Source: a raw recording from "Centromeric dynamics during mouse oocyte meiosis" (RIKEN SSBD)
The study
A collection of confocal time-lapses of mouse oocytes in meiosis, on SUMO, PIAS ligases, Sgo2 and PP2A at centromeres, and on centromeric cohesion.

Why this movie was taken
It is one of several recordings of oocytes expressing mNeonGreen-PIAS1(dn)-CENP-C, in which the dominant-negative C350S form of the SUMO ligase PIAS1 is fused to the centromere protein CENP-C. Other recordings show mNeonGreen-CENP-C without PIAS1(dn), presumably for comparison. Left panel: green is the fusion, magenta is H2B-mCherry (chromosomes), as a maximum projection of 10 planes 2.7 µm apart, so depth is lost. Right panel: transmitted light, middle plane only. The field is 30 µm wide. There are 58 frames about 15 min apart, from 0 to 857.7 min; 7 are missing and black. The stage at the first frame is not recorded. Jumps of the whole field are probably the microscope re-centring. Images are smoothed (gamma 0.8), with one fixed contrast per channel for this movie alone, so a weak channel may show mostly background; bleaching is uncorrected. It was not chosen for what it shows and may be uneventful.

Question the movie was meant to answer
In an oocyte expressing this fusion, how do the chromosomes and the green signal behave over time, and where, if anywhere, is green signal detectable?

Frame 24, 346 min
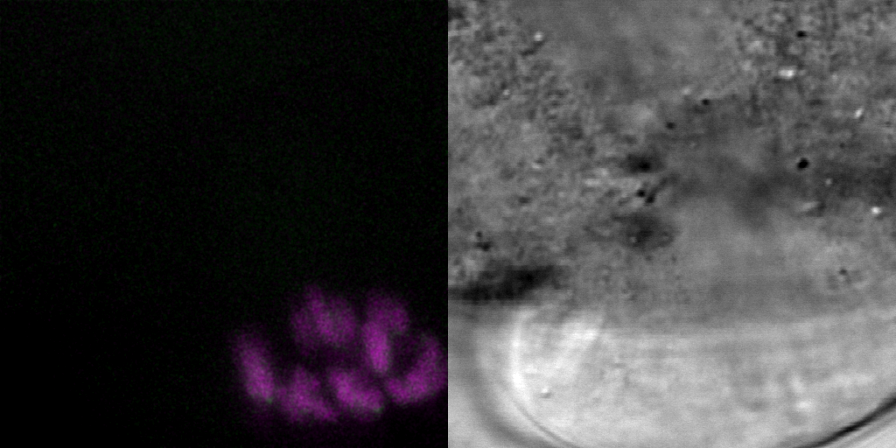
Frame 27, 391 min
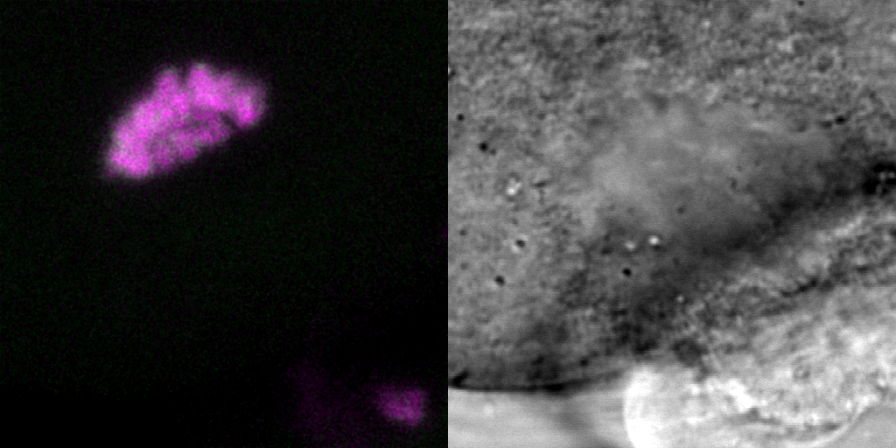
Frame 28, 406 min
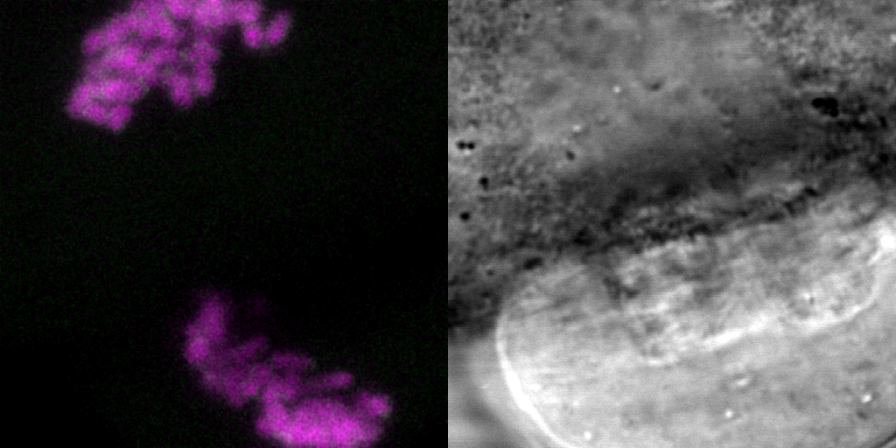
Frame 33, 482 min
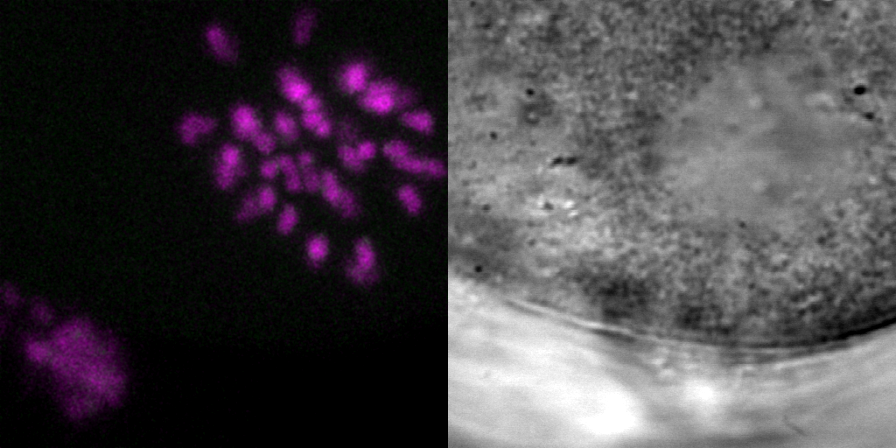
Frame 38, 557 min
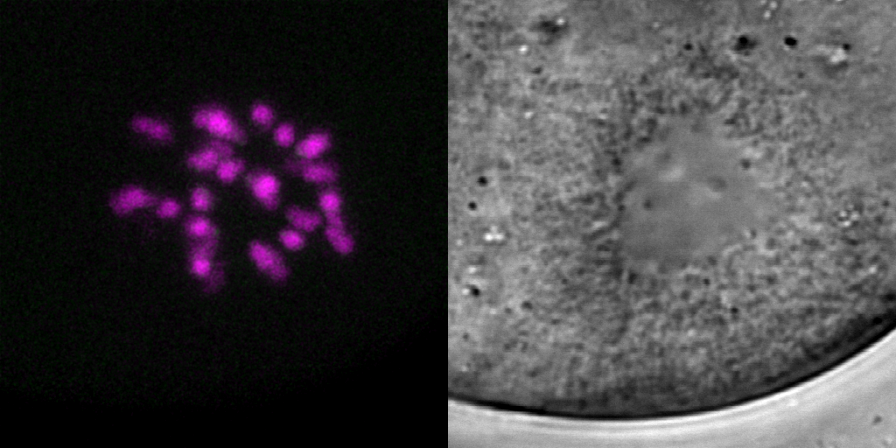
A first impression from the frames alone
The chromosome coat returns at the end of anaphase I and leaves again as meiosis II begins. Seen: the mNeonGreen coat fades through meiosis I to near background by 331 min, is clearly back on the clumped retained chromosomes at 391 min, is weaker by 406 min and has largely gone by 482 min. My earlier measurement found that it also more than doubled relative to H2B-mCherry, so packing alone is not enough. Bleaching cannot restore signal. Inference: general chromatin binding of a CENP-C-bearing protein may be switched by CDK1-dependent phosphorylation, being high at envelope breakdown and anaphase exit and low in prometaphase and metaphase. The same return with CENP-C alone points to the CENP-C part.

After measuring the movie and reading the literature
CENP-C fusion re-coats chromosomes as meiosis I ends
In all five filmed egg cells that divided, a glowing centromere protein that had mostly left the chromosome arms spread back over the whole chromosomes for roughly an hour at the end of the first division and then left again; why it does so was not tested.

The cause was not tested: no movie changes or reports CDK1 activity, and there is no tag-only control. What follows is a firm observation with an inferred mechanism.

Fluorescent CENP-C should mark centromeres, but in these overexpressing oocytes it also coats whole chromosomes. In 5 of 5 oocytes that divided, this coat is weak in metaphase I, returns at the end of anaphase I, and leaves as meiosis II begins. Three carry PIAS1(dn)-CENP-C and two CENP-C alone, so PIAS1(dn) is not needed. The single oocyte that stayed in metaphase I for 873 min, L24, never regained it, which argues against elapsed time, synthesis or maturation.

In L23 the median green-to-H2B ratio goes from 0.15 to 0.37 at 391 min and to 0.17 two frames later. Maximum projection of a tight clump raises brightness, so it could imitate this. But pixels of equal H2B brightness still go 0.155, 0.436, 0.171, and the rise survives other thresholds, backgrounds and leaving gamma in. Integrated green on the measured set exceeds the whole metaphase total in four of five oocytes; in L25 it only equals it, still about twice the expected half. Projection cannot easily add green without H2B.

Some findings limit the first reader's account. The coat is still visible at 331 min. The polar-body set is coated too, at times less. L23 lacks clear centromere dots, unlike the others, so it is not the best example. And high coating at envelope breakdown is poor evidence for a CDK1 switch: the PIAS1(dn) fusion is excluded from the nucleus beforehand, so breakdown gives access, while the early fall mixes bleaching, turnover and unbinding.

A CDK1-restrained chromatin-binding mode fits the timing. RepoMan in human cells, the nearest case I opened, is driven onto chromosomes at anaphase by Cdk1 loss, shown with an inhibitor (PMC4703885). Against it, CDK1 promotes CENP-C binding to CENP-A nucleosomes (PMC8942963), so arm binding would need opposite control. Aurora kinases, phosphatases or a general change in chromatin would look the same. I put CDK1 at about 45%.

The source is probably Ding et al. 2018, which could not be read and may already show the coat. What remains new in what I could read is the case, not the kind: a CENP-C fusion, between meiotic divisions, reversing at meiosis II. Endogenous CENP-C may not behave so. The practical point is that a CENP-C-targeted enzyme was briefly not confined to centromeres in 3 of 3 dividing PIAS1(dn) oocytes.

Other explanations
1. Compaction, overlap and maximum projection. It does raise both colours, but H2B is an internal control, matched-brightness pixels rise, and integrated green rises above the expected half in 5 of 5. About 5% as main cause.
2. Display black level or gamma. Against: matched brightness, and the rise remains with gamma left in. About 3%.
3. New synthesis or fluorophore maturation. Against: the signal falls again within 15-60 min and L24 does not rise. About 3%.
4. Chromatin-side change (loss of mitotic histone phosphorylation, altered charge or surface) admitting many proteins, so not CENP-C specific. In L23 green is rim-enriched in metaphase (rim/core 1.8-1.9) and flatter on the clump (1.2-1.4), but clumping alone could flatten it. About 25%, untested.
5. Aurora B/C loss or phosphatase gain rather than CDK1 directly. Overlaps with the CDK1 reading; cannot be separated.
6. Tag effect: no tag-only movie; free tag is not expected to bind chromatin (established knowledge). About 4%.
7. Physiological CENP-A/CENP-C loading at exit. Against: signal covers whole chromosomes and is lost again. About 5%.

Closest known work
Nearest opened: PMC4703885, RepoMan in human cells. Same: limited chromosome binding in prometaphase, bulk targeting at anaphase on Cdk1 inactivation, induced early by roscovitine. Differs: a phosphatase scaffold in mitosis, with the mechanism tested. Left as new: the behaviour for a CENP-C fusion, between two meiotic divisions, and its reversal at meiosis II entry, without mechanism.
PMC8942963 (opened): CENP-C FRAP in chicken cells; same protein, CDK1 favours CENP-A binding; no arm coat in the passages read.
PMC6891089 (Watanabe 2019; tried, not open): known only through citing papers.
PMC10721191 (opened): Drosophila oocyte CENP-C, ectopic on chromatin when CID is overexpressed; no transient whole-chromosome coat in the passages read.
PMC5839545 (opened): CENP-T binds DNA; no anaphase coating found.
PMC11879092 (abstract only): plant CENP-C DNA-binding regions help targeting.
PMC8629431 and PMC12436617 (opened): mouse oocyte cohesion; no CENP-C coat in the passages read.
PMC6168559 (abstract only): CDK1 inactivation at anaphase I in mouse oocytes.

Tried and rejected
- Clipping: none in green at frames 22-33.
- Pooling both chromosome sets blurred the result; sets were then separated.
- L19 frame 26: H2B is 3920 against 4492 for all metaphase chromosomes, so the mask may hold both sets. It is therefore compared with the whole, not the half.
- L25: integrated green does not exceed the whole metaphase total (1622 against 1672 at frame 26), the weakest case.
- Rim/core ratio as evidence of a distinct surface coat: confounded by clumping, blur and dots.
- Size of return between constructs as an effect of PIAS1(dn): 3 against 2 oocytes, separate contrasts, 15-20 min sampling, many black frames. Not claimed.
- Envelope breakdown as a second low-CDK1 state: confounded by nuclear exclusion.

